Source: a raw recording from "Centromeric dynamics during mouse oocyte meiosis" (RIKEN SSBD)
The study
The collection is confocal time-lapses of mouse oocytes in meiosis, made to follow SUMO, PIAS ligases, Sgo2 and PP2A at centromeres, and centromeric cohesion.

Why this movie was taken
It is one of several recordings of oocytes expressing a dominant-negative PIAS tethered to kinetochores through CENP-C and a Rec8 fragment. Here the fragment is, by its name, non-cleavable (nc); companion movies use a cleavable one. Left panel: fluorescence, a maximum projection of 10 planes 2.6 µm apart; green is mNeonGreen on the fusion, magenta is H2B-mCherry (chromosomes). Right panel: transmitted light, middle plane. Field 30 µm, 0.119 µm per pixel. 161 frames about 5.86 min apart, 0 to 937.1 min; the stage at the first frame is not recorded. Smoothed, gamma 0.8, one fixed contrast per channel, bleaching uncorrected, so weak green may be mostly background. Projection hides depth. Field jumps are probably re-centring; 8 frames are missing and black. The recording was not chosen for what it shows.

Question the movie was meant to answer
When PIAS(dn) is tethered to kinetochores through a non-cleavable Rec8 fragment, where is the fusion seen over time, and how do the chromosomes behave?

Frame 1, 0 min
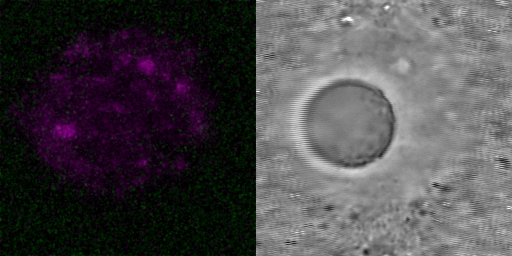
This is a mouse oocyte still in prophase I arrest, with its germinal vesicle (nucleus) intact. H2B-mCherry lies within a rounded territory roughly 23 µm across, as faint, diffuse chromatin with a few brighter clumps, probably heterochromatin. The smooth 10 µm sphere in transmitted light is the large, compact nucleolus typical of these nuclei. No individual condensed chromosomes are resolved, and no bright chromatin rim encircles the nucleolus, although the dim signal and projection could hide one.

On resuming meiosis, an oocyte normally breaks down this nucleus, condenses its bivalents and aligns them on a spindle. At anaphase I, separase cleaves the cohesin subunit Rec8 along the arms, separating homologues, while Sgo2-PP2A protects centromeric Rec8 so that sisters stay paired until meiosis II.

PIAS proteins are SUMO ligases. The fusion should bring dominant-negative PIAS to kinetochores through CENP-C, to interfere with SUMOylation there. Separase should be unable to cut the non-cleavable Rec8 fragment, so the fusion should stay tethered through anaphase I, whereas a cleavable version could be released.

For now, the fusion shows no kinetochore foci; its mNeonGreen signal is indistinguishable from background noise. It may not yet have accumulated, perhaps because expression is recent.

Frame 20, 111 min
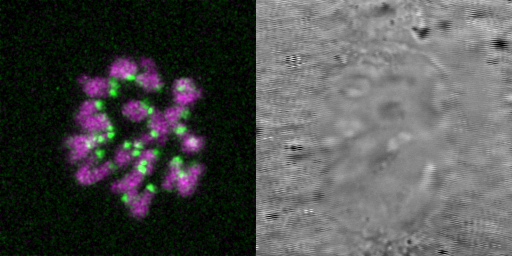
The oocyte has left prophase arrest and entered prometaphase I. Its chromatin gathers into clumps by 64–70 min while the nucleolus is still intact; the nucleolus is gone by 76 min and the nuclear outline blurs, so germinal vesicle breakdown probably falls between 70 and 76 min, driven by rising Cdk1 activity. Condensation thus begins before the nucleus opens. H2B-mCherry then resolves into compact, separate bodies, mostly bivalents, drawn into a cluster about 16 by 19 µm; condensation probably explains much of the brightening.

The fusion appears after this: no foci at 76 min, faint ones at 82 min, clear ones at 88 min, and sharper ones by 111 min. Many sit at chromosome ends, some in close pairs, as expected for kinetochores on telocentric mouse chromosomes. Such rapid loading suggests that envelope breakdown admits cytoplasmic fusion, or that Cdk1 increases CENP-C binding; low expression alone, my earlier suggestion, now seems less likely.

Many peripheral chromosomes point their foci inward, perhaps toward an unlabelled central microtubule mass. Alignment has not occurred, and separase resistance remains untested.

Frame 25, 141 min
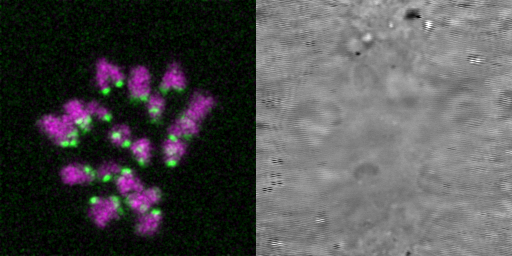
The bivalents are now spreading outward and separating without congressing, which is still early prometaphase I. The chromosome set widens from about 16 by 19 µm to about 21 by 21 µm, with most of the widening by 129 min, and no plate has formed. Several outer bivalents carry two fusion foci side by side on their inward face, with their arms pointing out. This is clearest along one edge, where neighbouring bivalents look V- or heart-shaped.

In other mouse oocytes, kinetochores engage a growing microtubule ball while chromokinesins push the arms outward. A similar balance probably explains this layout, although microtubules are unlabelled. The more central bivalents may simply lie above or below the ball in projection.

Paired foci facing the same way suggest that homologous kinetochores are not yet under opposed, biorienting tension. About an hour after breakdown that is expected, so it does not implicate PIAS(dn). The fusion stays at kinetochores; anaphase has yet to test its retention.

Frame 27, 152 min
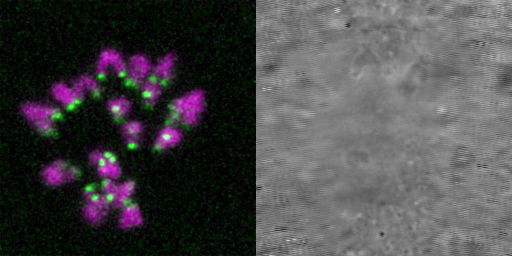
The oocyte stays in prometaphase I, and its bivalents are now redistributing rather than spreading further: the set remains about 21 µm across. Neighbouring bivalents separate into an arc along one side, with most fusion foci still on its inner face. A broad chromosome-free area opens inside the arc, while several bivalents gather at the opposite end. This may be an early stage of the "prometaphase belt" described in other mouse oocytes, where chromosomes ring the forming spindle with arms outward. A tilted view of that ring, or bivalents at different depths, could also explain those still in the middle.

In one V-shaped bivalent at the arc's crest, the two foci separate from about 1.8 to 2.4 µm. Homologous kinetochores may be pulled apart, but rotation in projection is equally plausible, so biorientation is not established.

The fusion stays on kinetochores while chromosomes move; no plate or anaphase is visible.

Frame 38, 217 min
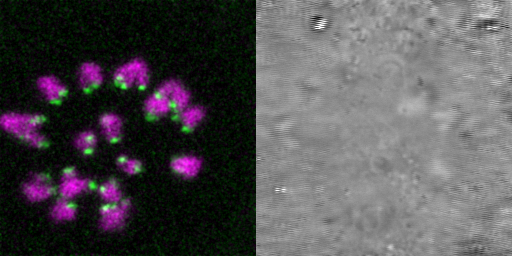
The oocyte remains in prometaphase I, and its bivalents are rearranging from an arc into an open ring. The set broadens to about 24 by 20 µm, and on most rim bivalents the fusion foci still face inward. This strengthens the prometaphase-belt interpretation: kinetochores probably engage a central microtubule mass while the arms are pushed outward. Three smaller bivalents now lie inside the ring, perhaps above or below that mass.

One of these separates from the crowded group between 164 and 176 min and moves inward. By 205 min its foci sit at opposite ends, about 2.3 µm apart at 217 min, as in a bivalent stretched between opposing pulls. Most others are not arranged this way, and one rim bivalent splays its foci apart around 187–205 min, then looks closed again, so the attachments may be unstable or the bivalent may have rotated.

About 2.5 h after envelope breakdown, the lack of a plate is not clearly abnormal. The fusion remains at kinetochores, and anaphase has not begun.

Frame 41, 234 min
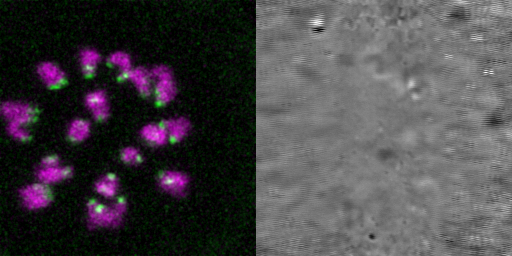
The oocyte remains in prometaphase I, about 2.6 h after envelope breakdown, and its bivalents are spacing themselves more evenly around the open ring. The crowded group on one shoulder loosens: by 228 min one or two bivalents have shifted along the rim, partly filling the gap beside an isolated neighbour. Rim foci mostly still face inward, so kinetochores probably remain engaged with the same unlabelled central microtubule mass.

Individual bivalents are still changing attachment or orientation. At the end opposite the arc, one opens into a U between 223 and 228 min; its outer foci move from about 1.9 to 3.3 µm apart and stay wide. Homologous kinetochores may be pulled sideways, though rotation or an overlapping bivalent could contribute. The smallest inner bivalent instead loses its clear two-ended pattern, weakening my earlier hint of stable opposing tension.

Some foci fade and return between frames, probably by slipping between the widely spaced planes, so this is not evidence of fusion loss. No plate or anaphase is visible.

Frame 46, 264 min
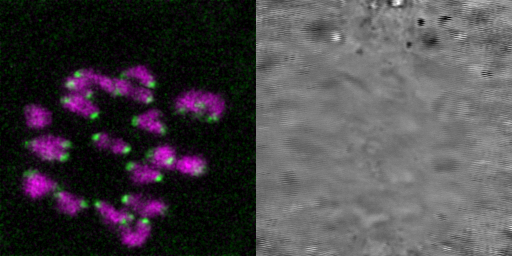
The oocyte is moving from the belt stage into biorientation, as several bivalents come under opposing pulls along a shared axis. The smallest inner bivalent regains foci at opposite ends by 240 min, and its span grows from about 2.3 to 3.9 µm by 264 min, with its chromatin thinning in the middle. This reverses my doubt about it at 234 min, although it may also be rotating into the projection plane. At least three neighbours now show similar end-to-end foci, 3.5–3.8 µm apart and nearly parallel to it. Rotation alone is unlikely to align them this way; the unlabelled microtubule mass has probably become bipolar, with chiasmata and arm cohesion resisting the pull.

The ring stays open through 252 min, then distorts as bivalents redistribute. Some outer bivalents still lack clear opposed foci, and no plate has formed. In other mouse oocytes, biorientation also comes gradually, so this timing, roughly 3 h after breakdown, does not implicate PIAS(dn). The fusion remains at kinetochores, with no homologue separation visible.

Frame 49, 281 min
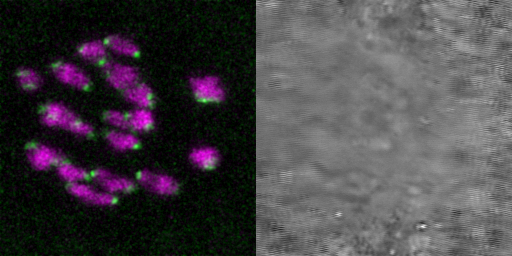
The oocyte is extending biorientation to more of its bivalents, still in prometaphase I. One bivalent on the rim shows the conversion: its two fusion foci sit together on its inward face, about 2.5 µm apart, through 269 min, then it swings and stretches into a rod with foci near opposite ends, almost 6 µm apart, by 281 min. Homologous kinetochores have probably exchanged side-by-side attachment for pulls toward opposite poles. Many neighbours now lie parallel to it, strengthening the case for a bipolar spindle, while arm cohesion still links the homologues.

Congression lags behind this: bivalents remain spread along the shared axis, and no plate has formed. Two compact bivalents are left about 3 and 5 µm from the main group, each with its foci on one side, so they probably lie nearer one pole without opposed attachments. They could yet congress, so this is not evidence of a PIAS(dn) effect. The smallest inner bivalent now abuts a larger one, obscuring its stretch. The fusion stays at kinetochores; anaphase has not begun.

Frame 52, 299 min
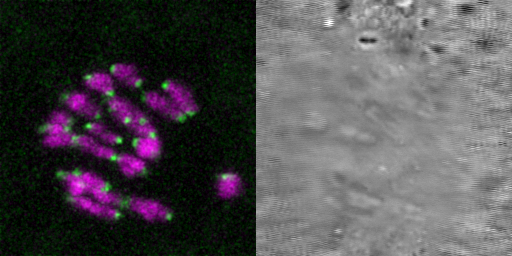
The oocyte is extending biorientation and beginning to gather stray bivalents, but is still in prometaphase I. Of the two compact bivalents set apart at 281 min, one is reached by or meets a neighbour by 293 min; by 299 min the pair lies side by side, with fusion foci toward opposite ends, about 4.5–5 µm apart. It has probably exchanged one-sided attachment for pulls toward both poles, though overlap makes pairing of foci uncertain. A small bivalent beyond the opposite side apparently jumps about 4–5 µm inward between 293 and 299 min, and now overlaps others there.

The other compact bivalent remains unincorporated: its gap to the nearest neighbour widens to about 6 µm, and its foci swing from one side to the other, suggesting unstable or one-sided attachment. A persistent laggard would be worth noting, but delayed congression does not implicate PIAS(dn).

The smallest inner bivalent probably reappears, clearly two-ended at 3.9 µm. Neighbours stay parallel without a plate. The fusion remains at kinetochores, with no anaphase.

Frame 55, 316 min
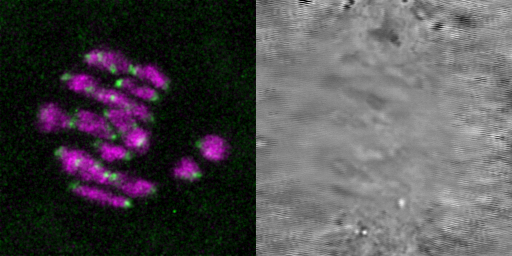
The oocyte is still in prometaphase I, about 4 h after envelope breakdown, and its chromosomes are only partly gathered: most bivalents stack in parallel, but another slips off the edge. That compact bivalent, with fusion foci at both sides at 305 min, lies about 4 µm farther out relative to its neighbours by 310 min, with its foci now mainly on the outward side. It has probably lost or failed to stabilise one opposed attachment and been pulled toward a pole.

The long-standing stray bivalent keeps its foci facing inward from 305 to 316 min. Since the two strays' kinetochores now face each other, the pole may lie between them; I would therefore place the outer one beyond the pole rather than simply nearer it. Microtubules are unlabelled, so this is a guess.

Meanwhile, two upper rods draw closer to the stack, but no plate forms. One bivalent at the opposite margin also turns its foci inward. Error correction may explain such reversals, so PIAS(dn) is not implicated. The fusion remains at kinetochores, with no anaphase.

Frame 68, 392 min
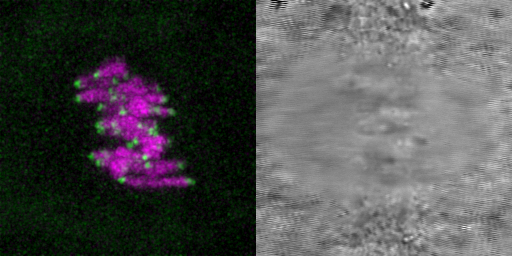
The oocyte has completed most of its congression and now holds its bivalents in a rough, uneven metaphase-like plate, about 5.3 h after envelope breakdown. All three outliers are recovered early: the inner stray abuts the group by 322 min, and the long-standing outer stray and the bivalent at the opposite margin reach it by 334 min. This rules out the persistent laggard I raised earlier. One compact bivalent still bulges from the plate's edge at 375 min and lies closer among the rods at 392 min, perhaps still adjusting its attachments.

Fusion foci now cap many rods at both ends; the lowest rod stretches from about 6.6 to 8 µm between foci. In transmitted light, a smooth, faintly striated zone excludes granules along the same axis, supporting a bipolar spindle. Chiasmata and arm cohesion probably still resist the pull.

The plate remains stepped, with the lowest rods displaced toward one pole, but PIAS(dn) is not implicated without a control. The fusion remains at kinetochores; separase has yet to test it.

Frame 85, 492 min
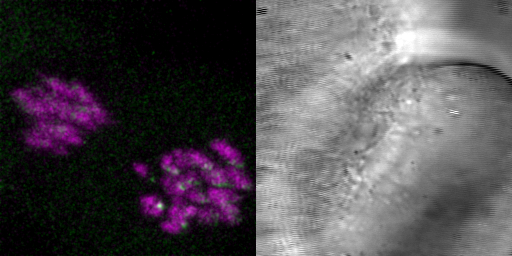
The oocyte has entered anaphase I and separated its chromosomes into two sets, probably because separase cut endogenous Rec8 along the arms. The uneven plate first tightens, with its span along the spindle falling from about 14 to 10 µm by 457–463 min, then widens to about 13 µm at 474 min as its bivalents become harder to resolve, perhaps as homologues begin to part. By 480 min the sets lie about 14 µm apart, centre to centre, with a few rods trailing toward the midzone, and by 492 min about 19 µm, so anaphase begins roughly 6.7 h after envelope breakdown. The fusion did not hold the homologues together, as expected if its Rec8 fragment is only a linker outside cohesin. Transmitted light shows a rounded lobe around one set, with a notch beside it, suggesting polar body extrusion.

The fusion still caps kinetochores at 474 min and dims on both sets at 480 min, but by 492 min many foci are distinct again on the lobe's set and weaker ones mark the other. Movement during the scan, depth and bleaching could all contribute to the dimming. The fusion therefore stays on kinetochores through anaphase I, which fits separase resistance without proving it. A small body lies between the sets, beside the lobe's set; it may be a lagging chromosome or a prematurely separated chromatid, which this view cannot distinguish.

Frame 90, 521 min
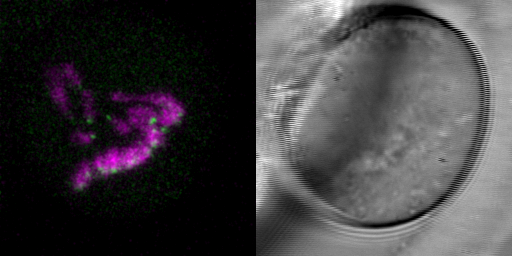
The oocyte is pinching off its first polar body. By 521 min a nearly complete rounded boundary, about 24 by 26 µm and far smaller than a whole mouse oocyte, encloses the chromosome set still in view. That set is therefore probably the polar body's, while the other, presumably retained by the oocyte, leaves the field as re-centring follows the smaller cell. Chromosome behaviour from here may not represent the oocyte's.

The polar-body set loosens and reshapes. Its compact cluster becomes a horseshoe by 504 min, with a small body trailing toward the oocyte, then a curved band about 16 µm long beside dimmer, scattered bodies at 521 min. These bodies lie inside the rounded boundary, on its oocyte-facing side, and probably at a different depth. Weakening spindle organisation, late arrival of lagging chromosomes or rotation could explain this. Some small bodies may be single chromatids, but sister separation is not established.

Discrete fusion foci stay on several chromosomes from 498 min, including outlying ones. Persistence past anaphase fits separase resistance, but CENP-C binding alone could also explain it.

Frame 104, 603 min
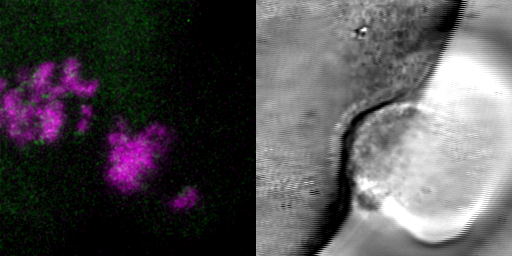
The oocyte has separated a polar body holding its own chromosomes, and both cells' chromosomes stay condensed, as expected if meiosis II begins without a nucleus reforming. The dim bodies beside the curved band at 521 min gather into a distinct cluster by 551 min, remain joined to the main mass by faint strands at 580 min, and merge with it in projection by 592 min. A third set, made of discrete chromosomes, enters from the granular oocyte at 580–586 min while both clusters still lie in the extruded cell. The dim bodies are therefore most likely the polar body's: its chromosomes lay in two groups at different depths, and the newcomer is the oocyte's set.

By 603 min the small cell nestles in a dent of the much larger oocyte. The oocyte's set shows several discrete chromosomes but no plate, while the polar body's set, about 12 µm away, is compact and blurred. One small body lies beyond it and another at the oocyte set's edge; dyads and single chromatids cannot be distinguished.

The fusion marks distinct foci on the polar body's main mass through about 580 min, some 100 min after anaphase was first seen, then fainter ones. Foci also mark the oocyte's set from 592 min, though they look soft at 603 min. Depth, bleaching or real loss could explain the weak signal.

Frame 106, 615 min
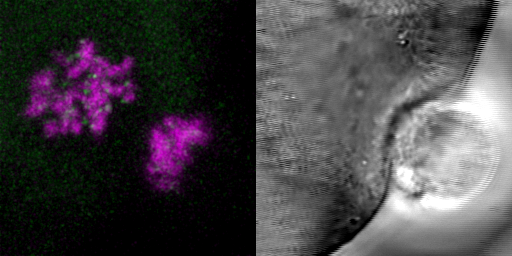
The oocyte keeps its chromosomes condensed with the fusion at kinetochores, about 2 h after anaphase was first seen, consistent with early meiosis II. By 615 min its set resolves into a loose group about 13 by 12 µm, with short arms projecting from several edges. No plate is evident, though one viewed end-on could look similar, so failed alignment cannot be claimed.

Sharper fusion foci return on this set from 609 min, many in its interior. This makes loss an unlikely reason for their faintness at 603 min; depth is the better explanation. Persistence still fits separase resistance, without excluding CENP-C binding alone.

The small body at the oocyte set's edge stays separate at 609 min but not at 615 min, perhaps having joined the set. The one beyond the polar body's set fades by 609 min and vanishes. The polar body's outline also shrinks, from about 17 to 12 µm, so a shift in depth probably explains both better than chromatin degradation or cell shrinkage. Its chromosomes remain a blurred mass with few clear foci.

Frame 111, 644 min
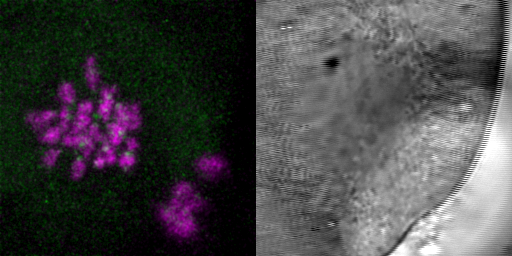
The oocyte is spreading its chromosomes into a rosette, probably in prometaphase or early metaphase II, about 2.5 h after anaphase I was first seen. The set lengthens from about 11.5 to 15 µm in one direction, and roughly 20 short bodies become distinguishable, many radiating around the rim. Between 633 and 638 min one rod, about 3 µm long, comes to project from the edge, with a gap at its base. Microtubules may hold kinetochores centrally while arms are pushed outward, but a plate turning end-on would look similar. The number would suit 20 dyads, but overlap prevents a reliable count and sister separation is not shown.

The fusion still marks many foci in the set's interior, consistent with retention at kinetochores.

The polar body's set divides into a main mass and a smaller one, about 6 µm apart by 644 min. Its chromosomes may be dispersing without a stable spindle. However, the polar body leaves the middle plane as the oocyte's margin moves in, so rotation could also expose an existing gap.

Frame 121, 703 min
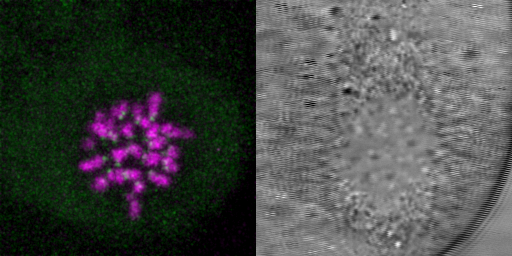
The oocyte is probably holding its chromosomes on a meiosis II spindle that is turning end-on, about 3.5 h after anaphase I was first seen. By 703 min the middle plane shows a rounded, granule-free zone about 11 by 13 µm, directly beneath the chromosome set. Spindles exclude organelles this way, and the dark spots inside may be chromosomes. This favours the end-on-plate reading of the rosette I offered at 644 min, although a prometaphase belt would look similar.

The set stays about 14 by 15 µm while its members rearrange: an opening near the centre is clearest at 685 min, and two long rods project from its rim by 703 min. Fusion foci mark the inner ends of these rods, as expected for telocentric kinetochores held inside with arms outward. The fusion remains; sister separation is still unresolved.

The polar body's smaller mass fades by 685 min and its main mass by 703 min, while shifting around the oocyte's set. Rotation, depth and re-centring explain this better than degradation.

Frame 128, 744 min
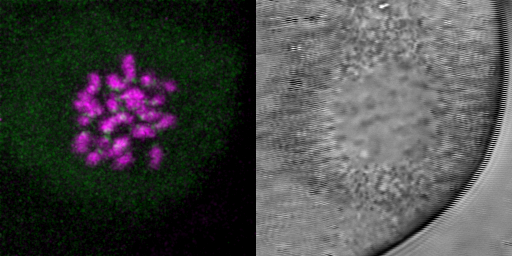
The oocyte keeps its chromosomes spread on what is probably an end-on meiosis II spindle, but their positions are not settled, about 4 h after anaphase I was first seen. The set tightens only slightly, to about 12 by 13.5 µm. The granule-free zone, now about 12 µm across, coincides with it, and dark streaks inside are probably chromosomes in the middle plane, which supports a plate seen face-on.

Rim chromosomes shift most. The lower projecting rod looks detached at 709–715 min, two bodies lie there at 726–738 min, and one elongated body stands apart by 744 min. Microtubules probably still move these chromosomes, though tilt could contribute. Two bodies with a focus between them at 732 min could be separating sisters or neighbouring dyads.

Fusion foci persist between chromosomes and at several inner ends. Diffuse cytoplasmic fusion signal is also present, so foci may be replenished, making separase resistance harder to infer. Neither anaphase II nor release of the fusion is evident.

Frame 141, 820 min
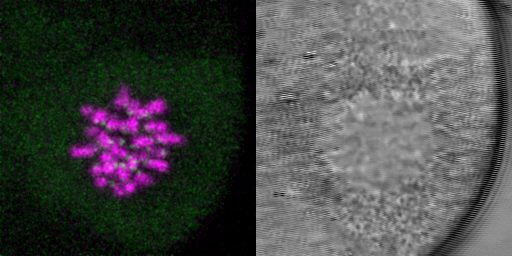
The oocyte is probably holding a metaphase II arrest, with its chromosomes still jostling on an end-on spindle about 5.5 h after anaphase I was first seen. The set stays about 12–13.5 µm across and the granule-free zone keeps its size beneath it, so the spindle persists without visible anaphase II. In other mouse eggs, Emi2 restrains the APC/C at this stage until fertilisation.

The body standing apart at 744 min probably rejoins: by 756 min one lies at that edge with a fusion focus at its inner end. Other rim chromosomes stick out or tuck in without one scattering away, so microtubules probably still retain them. By 820 min many rim chromosomes radiate outward, as expected for centrally held kinetochores. A V-shaped body at 785–808 min could be one dyad with splayed sister arms or two neighbours; sister separation remains unproven.

Fusion foci persist between chromosomes and at inner ends, showing continued kinetochore association, though replenishment or CENP-C binding could maintain them.

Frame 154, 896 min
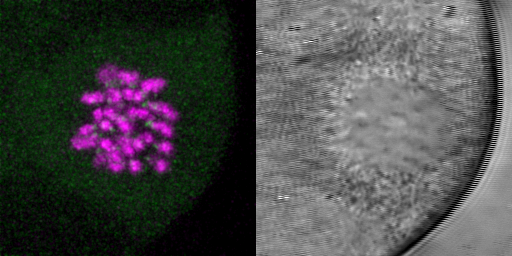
The oocyte is still probably holding its metaphase II arrest, about 6.9 h after anaphase I was first seen, but its chromosomes have not settled. The granule-free spindle zone persists beneath them, without visible anaphase II. The radial rosette gives way to rows of roughly parallel rods, clearest at 855–884 min. The plate may be tilting away from end-on, or its chromosomes may be rearranging within it.

One compact body stands apart at the edge by 873 min, about 2.8 µm from its nearest neighbour, looks elongated at 884 min, and lies closer to the set, about 2 µm away, by 896 min. Microtubules have probably retained it; tilt could explain part of this excursion.

About 20–27 bodies or lobes are distinguishable, against 20 dyads expected. This does not show that sisters have separated: the 20 bivalents of meiosis I also broke up into 22–25 lobes in this oocyte, and the two arms of one dyad can look like two bodies.

Fusion foci remain between chromosomes, though faintly. They show continued kinetochore association, not that sisters are still joined.

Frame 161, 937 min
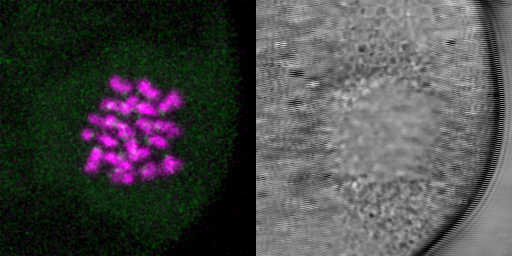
The oocyte ends the recording still in its probable metaphase II arrest, about 7.6 h after anaphase I was first seen. Its chromosomes stay within about 12 by 13 µm above the persistent granule-free spindle zone, without anaphase II.

Individual chromosomes still swing in place. One rod points outward at 914–925 min, then lies steeply along the set's edge by 931 min. Another holds a fusion focus at its inner end through 931 min, as expected for a telocentric kinetochore anchored inside with its arms free. The compact body apart at 896 min lies against its neighbour by 914 min, which supports microtubule retention. Loose rows persist, and overlap still prevents a count that would settle sister separation.

Fusion foci are slightly dimmer at 937 min but still discrete, so release is not evident. Overall, the fusion remained at kinetochores beyond anaphase I without blocking homologue separation. Oocytes given the cleavable version also keep weak foci in meiosis II, so persistence alone proves neither separase resistance nor a PIAS(dn) effect.

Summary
This mouse oocyte matures from prophase I arrest to a probable metaphase II arrest. Its nucleus is intact at 0 min; chromatin gathers into clumps by 64–70 min and the nucleus breaks down between 70 and 76 min. The fusion then appears at kinetochores, faintly at 82 min and clearly by 88 min. Bivalents spread into an open ring by 217 min, with kinetochores facing inward, probably on an unlabelled central microtubule mass. From about 240 to 299 min many bivalents stretch along a shared axis as homologous kinetochores biorient, while chiasmata and arm cohesion presumably resist. Strays are recovered by 334 min, a rough plate is present at 392 min, and it is tightest near 457–463 min. Between 474 and 480 min homologues separate in anaphase I, probably after separase cuts endogenous arm Rec8. A polar body pinches off around 521–603 min, its chromosomes lying in two groups for part of that time. Chromosomes stay condensed; the oocyte's own set comes back into view from 580 min and lies over what becomes a clear spindle zone by 703 min. They keep jostling without visible anaphase II until 937 min.

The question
The movie answers this partly. Localisation is clear through meiosis I: the fusion has no foci at 0 or 76 min, marks kinetochores from 82–88 min and caps biorienting bivalents at 234–392 min. Its foci dim gradually by about half or more before anaphase, which bleaching could explain. They remain after anaphase I (492–580 min) and between meiosis II chromosomes to 937 min, at a little under half their late meiosis I contrast. Bivalents congress slowly and unevenly, yet homologues separate by 480 min, so the fusion does not block anaphase I. Meiosis II chromosomes remain grouped but unsettled. Persistence fits separase resistance, but two companion oocytes with the cleavable version also keep meiosis II foci, at about a third of their late meiosis I contrast, so CENP-C binding or replenishment could also explain it. Without an oocyte lacking PIAS(dn), and with sister pairing unresolved, no PIAS(dn) effect can be assigned.

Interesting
1. Fusion foci appear within about 6–18 min of nuclear breakdown, although none are detected before it. Envelope breakdown may admit cytoplasmic fusion, or Cdk1 may promote binding. The timing is firm, the cause uncertain. Adding a nuclear localisation signal, or inhibiting Cdk1 just after breakdown, would separate these.

2. Several bivalents leave or lag behind the main group (281–316 min), yet all rejoin by 334 min. Error correction seems to remain effective with this fusion at kinetochores. I am fairly sure of the recovery, less of the attachments behind it. Labelled microtubules, cold-stable fibre assays and Aurora B/C inhibition, compared with controls, would test this.

3. A small body trails between the separating sets at 492–504 min, and the polar body's chromosomes then lie in two groups that merge in projection by 592 min. Lagging chromosomes or prematurely separated chromatids could explain this, with low confidence, because depth and rotation also contribute. Lobe counts of 20–27 in meiosis II add no support, since the 20 bivalents of this oocyte gave 22–25. Chromosome spreads with kinetochore counts, or finer z-steps with centromere tracking from anaphase I, would decide.

